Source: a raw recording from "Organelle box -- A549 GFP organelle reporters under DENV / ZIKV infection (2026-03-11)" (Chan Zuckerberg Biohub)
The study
Live A549 human lung adenocarcinoma cells, each well carrying one GFP-tagged organelle marker, are imaged in 3D every 6 h on a spinning-disk confocal under dengue infection, Zika infection or no infection (two replicate wells), so that markers can be compared across conditions.

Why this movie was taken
It is one of nine fields of the RPL36 marker in the dengue well (C4), and was not chosen for what it shows. Companion fields cover Zika (D4) and uninfected controls (A4, B4) with the same layout and fixed contrast. Left: GFP-RPL36, a ribosome marker, as a maximum projection that may not span the cells' whole depth, shown with gamma 0.7; the brightest parts can saturate. Right: label-free phase of the same field, one plane. 0.353 µm per pixel. Only four frames, at 0, 6, 12 and 18 h after the first; filming began a few hours after virus was added, and the dose is not given. No channel reports which cells are infected. Cells can move, divide or detach unseen between frames. Bleaching, drift and focus are uncorrected. Fields of one well may overlap and are not independent replicates.

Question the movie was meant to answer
Do the distribution or brightness of GFP-RPL36, or the shape and number of cells, change over 18 h in a dengue-infected well, and does any change differ from uninfected or Zika wells?

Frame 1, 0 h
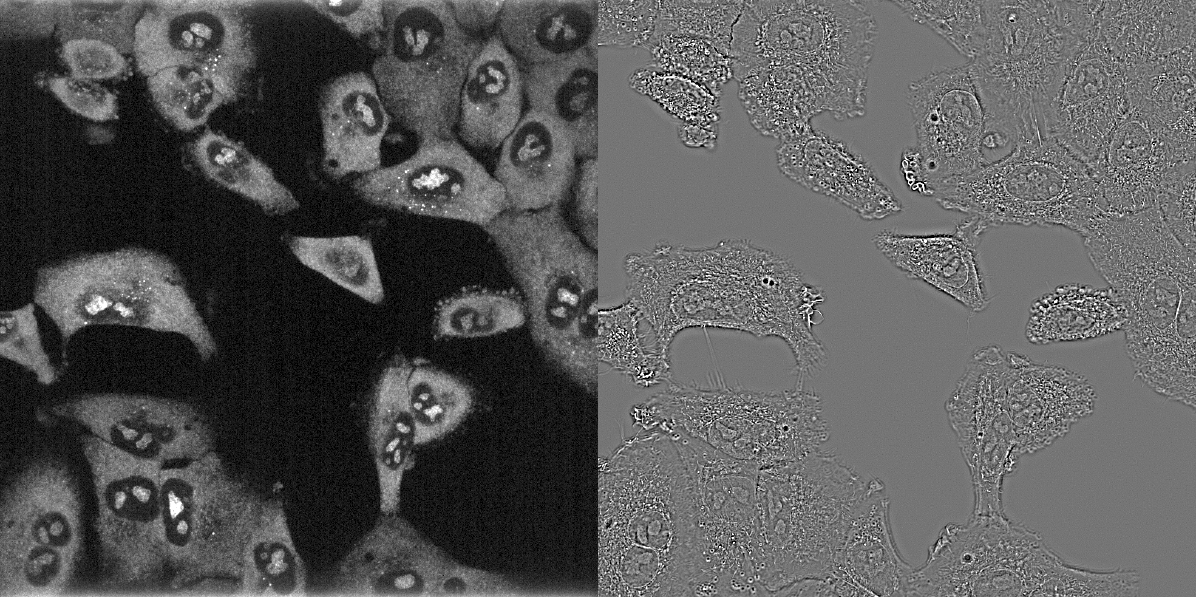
These A549 lung epithelial cells are building and using ribosomes, and GFP-RPL36 marks both ends of that pathway. RPL36 is a large-subunit protein: made in the cytoplasm, it is imported into the nucleus, joins pre-60S particles in the nucleolus, and returns to the cytoplasm in subunits that translate mRNA. The frame fits this steady state, with bright, lobed nucleoli, dark nucleoplasm and diffuse cytoplasmic signal, although some of the signal could be unassembled protein. Many nucleoli are large and irregular, as expected of growing tumour cells. The small angular cell in the gap has faint ones although phase shows its nucleoli plainly, so either they hold less RPL36 or this taller cell's nucleus is poorly sampled by the projection. Bright cytoplasmic puncta beside some nuclei are unidentified, possibly lysosomes or tag aggregates.

Dengue's RNA genome must be translated by these ribosomes at the ER, and in other work infection represses host translation, in hepatoma cells measurably by 18 h at high dose, and also in A549 (PMC5225315). The experiment asks whether that disturbs ribosome distribution, nucleoli or survival. Virus was added hours ago, so this is not an uninfected baseline, and infected cells cannot be identified.

For now the cells look mostly healthy: flat, adherent epithelial islands surround open substrate, and one cell's smooth concave edge suggests cortical tension between adhesions. A few compact, rough-edged cells may be poorly spread or stressed, but two of them lie side by side without large nucleoli, so they could instead be daughters respreading after division.

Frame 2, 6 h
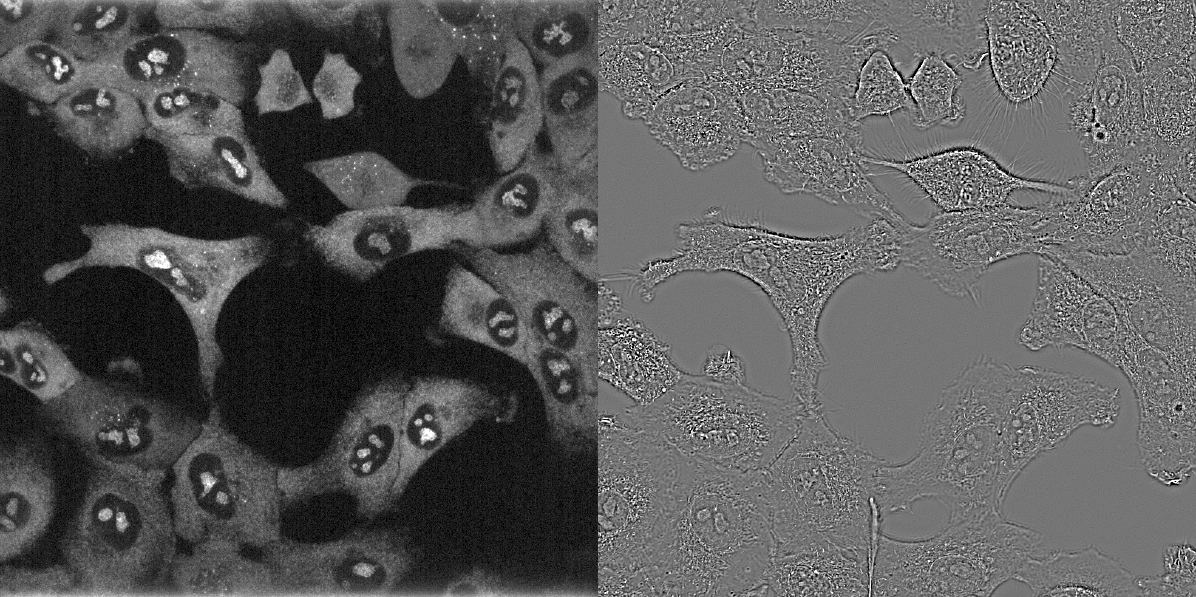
The population is still spreading, and some cells are dividing, with no field-wide collapse of ribosome production: most nuclei keep bright nucleoli and the cytoplasmic GFP-RPL36 stays diffuse.

The arched cell, recognisable by its paired nucleoli, has extended long arms to new anchor points, and the deeper concave arcs between them support the cortical-tension reading. Several compact, rough-edged cells seem to have flattened into spread neighbours with distinct nucleoli, which makes lasting stress less likely for them, although six-hour gaps leave their identities uncertain.

Two small adjacent cells of similar size and signal touch at a narrow phase-dense point. Their pale nuclei hold only fine specks, so they are probably daughters of a recent division that have not yet rebuilt nucleoli. Nearby, an oval and a spindle-shaped cell have drawn in, leaving retraction fibres. Each lacks a round nucleus and nucleoli and has instead a narrow GFP-poor bar, about 10 by 5 µm in the oval cell and 7 by 4 µm in the spindle one, matched in the spindle cell by a phase band. Condensed chromosomes excluding ribosomes would look like this, so both are probably in mitosis, near metaphase, rather than retracting from stress. A chromosome label would confirm it. Nothing here can be assigned to dengue.

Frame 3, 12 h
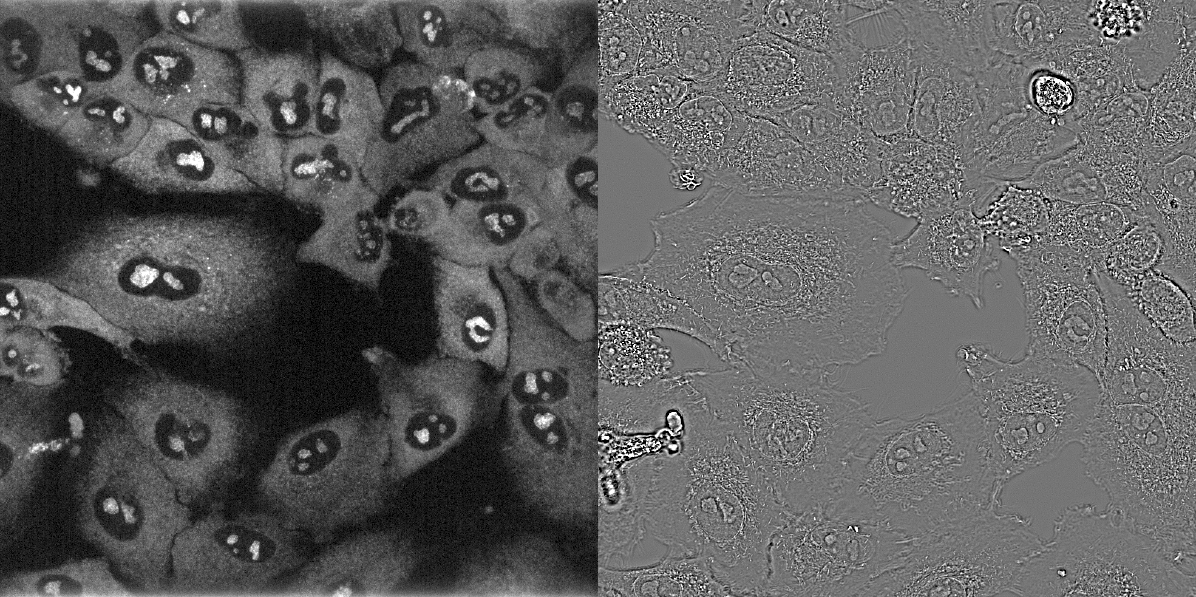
The cells are still closing the gaps and, where nucleoli were missing, have made or regained them, so ribosome production continues. The arched cell, matched by place and its unequal nucleolar pair, has probably swapped arms for a broad lamella. Phase shows that lamella reaching beyond the visible GFP-RPL36, whose outward fade suggests thinning cytoplasm rather than lost ribosomes.

Where the two small cells lay, two neighbouring nuclei now carry distinct nucleoli, up from about 1.3 times the cytoplasmic signal to about 2.5 and 1.8, supporting the reading of daughters rebuilding them after mitosis. The left nucleus is lobed. The oval and spindle cells' area is also filled by spread cells with nucleoli, as expected if both completed mitosis, though identities are uncertain. One nucleus at the gap has many small, weak nucleoli and a compact neighbour has faint patchy ones, which fits sister cells in early G1: in other human cells nuclei start with about ten nucleoli that later fuse (PMC6879204). Two compact cells farther along the island, with pale nuclei and little nucleolar signal, look like another young pair. Nucleolar stress could look similar.

A refractile round cell and large rough clumps are newly seen. The round one's GFP-RPL36 is broken into bright patches, unlike the even signal expected in a mitotic cell, so it and the GFP-bright clumps are probably dying cells or fragments. Uninfected fields also close gaps over this interval, so growth cannot be tied to dengue, and no death marker links the debris to it.

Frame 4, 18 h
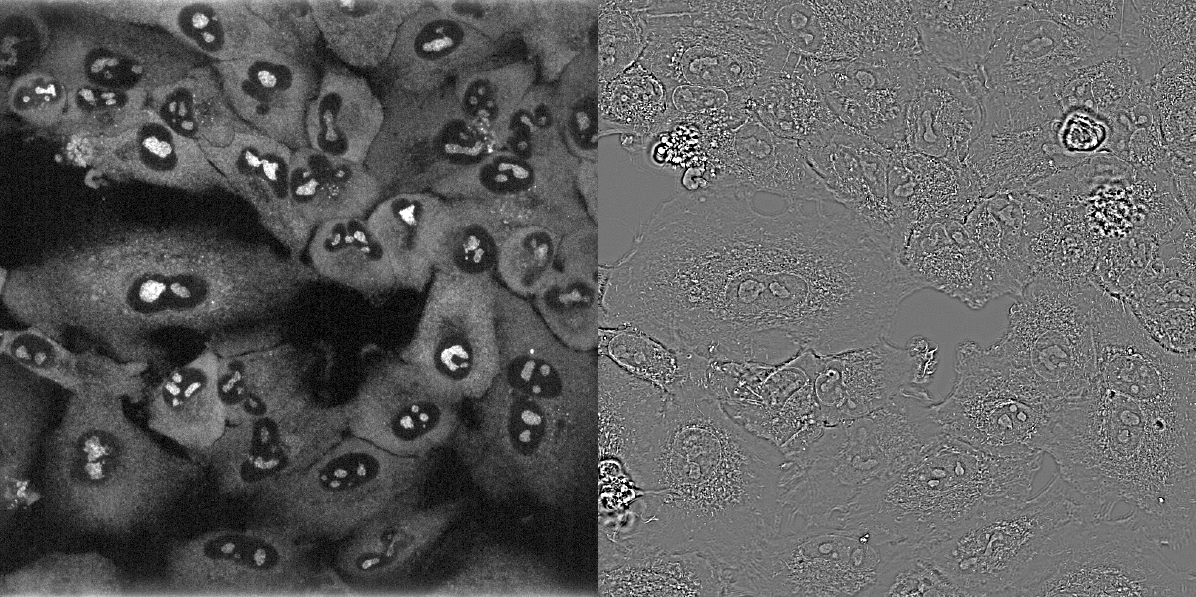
The cells have nearly closed the gap while still making ribosomes: nucleoli stay bright, the cytoplasmic GFP-RPL36 stays diffuse, and phase shows lamellae covering much of the former open substrate. The arched cell keeps its unequal nucleolar pair in a nucleus pinched between them, and its lamella now nearly meets its neighbours.

Where one cell had a cleft nucleus with faint nucleoli, a bright angular cell now borders a spread one that seems to hold several lobed or small nuclei, each with nucleolar signal. Faulty chromosome segregation or failed cytokinesis could explain this, but overlapping cells could too, and the division was not seen.

The nucleus with many small nucleoli is probably now the folded one with fewer, brighter nucleoli, its peak signal up from about 1.2 to 2.5 times the cytoplasm, and its compact neighbour probably now has one very bright nucleolus. The second compact pair has also gained nucleoli. These parallel recoveries favour fusion and growth of nucleoli after mitosis over lasting nucleolar stress. A refractile round cell persists nearby with a crumpled interior and fragmented GFP-RPL36. If it is the same one, it has stayed rounded for hours, which strengthens death over mitosis. Rough clumps also remain.

No field-wide ribosomal collapse appears over 18 h. Uninfected companion fields keep the same pattern and also close their gaps, so nothing here is distinctively dengue, but uncertain infection leaves its effect on an infected cell untested.

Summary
A549 cells assemble large ribosomal subunits in nucleoli and export them to translate in the cytoplasm. GFP-RPL36 shows this as bright nucleoli, dark nucleoplasm and diffuse cytoplasm, though it cannot separate assembled from free protein or measure translation. The pattern persists in most cells from 0 to 18 h, so there is no field-wide ribosomal collapse.

At 0 h epithelial islands border open substrate. By 6 h the arched cell has long, tensed arms, two small adjacent cells lack clear nucleoli, and two drawn-in cells have a GFP-poor bar in place of a nucleus, probably condensed chromosomes in mitosis. By 12 h nucleolated cells occupy those places, which fits daughters rebuilding nucleoli, although no division was followed through. Other compact cells with weak or many small nucleoli at 12 h have fewer or brighter ones at 18 h. The arched cell probably replaces its arms with a broad lamella, which nearly meets its neighbours at 18 h, when little gap remains. Cell cover rises from about 68% to 93%, and visible nuclei from under 30 to about 37 by eye, nearly all by 12 h, through division, migration or both. A refractile cell with fragmented GFP-RPL36 and large clumps, probably dying, appear at 12 h and remain at 18 h.

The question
This movie and a few companion fields answer the question in part. RPL36 keeps its nucleolar and cytoplasmic distribution in all four frames. Typical cell signal falls by about a fifth, but it also falls by about 12% and 22% in two uninfected fields, 11% in a second dengue field and 22% in two Zika fields. Bleaching or cell flattening could therefore explain it. Only about 0.1% of the field saturates, mostly within nucleoli, so saturation matters there and not in the cytoplasm.

Shape and number change: cells spread, nuclei become more numerous and the gap narrows. Uninfected fields do the same, with cover rising from about 60% to 85% and 94% and nuclei in one from about 22 to 35 by eye, so these changes are not dengue-specific. The Zika fields differ: at 18 h several cells are filled with large vacuoles that exclude GFP-RPL36. This resembles the ER-derived vacuolation reported for Zika elsewhere (PMC6971992) and was not seen in the two dengue fields. Refractile material rises in this field and the second dengue field but not in two uninfected ones. That hints at more death under dengue, but the fields are few and each condition has only one or two wells. Without an infection marker or dose, a stable pattern could mean RPL36 resists dengue, infection is still early, or few cells here are infected. Host translation could fall without changing where ribosomes are.

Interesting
1. One cell near the gap has a C-shaped, nearly closed nucleolus around a dark centre at 12 h, and probably the same cell does at 18 h, with the same outline in phase. This could be a nucleolar vacuole, a fold, two nucleoli fusing or altered rRNA synthesis. An uninfected field has a ring-shaped nucleolus at 18 h, so it need not reflect dengue. Z-stacks, fibrillarin and nascent-RNA labelling with viral staining, compared with controls, would test the cause.

2. The arched cell keeps one unequal nucleolar pair for 18 h with no division seen, while becoming very broad, and its nucleus is pinched between the two nucleoli by 12 h. It may be polyploid, senescent or simply a well-spread cell at a free edge. I am fairly confident of its identity and much less of the cause. DNA content, EdU and p21 would distinguish these.

3. At 18 h a spread cell near the gap seems to contain several lobed or small nuclei, and one probable daughter nucleus is lobed from 12 h. Failed cytokinesis or missegregation could explain this, but so could overlapping cells. Uninfected A549 also show budded nuclei at 18 h, so this may be ordinary for the line. Confidence is low. Membrane and DNA labels with imaging every few minutes would decide, and more control fields would give the background rate.

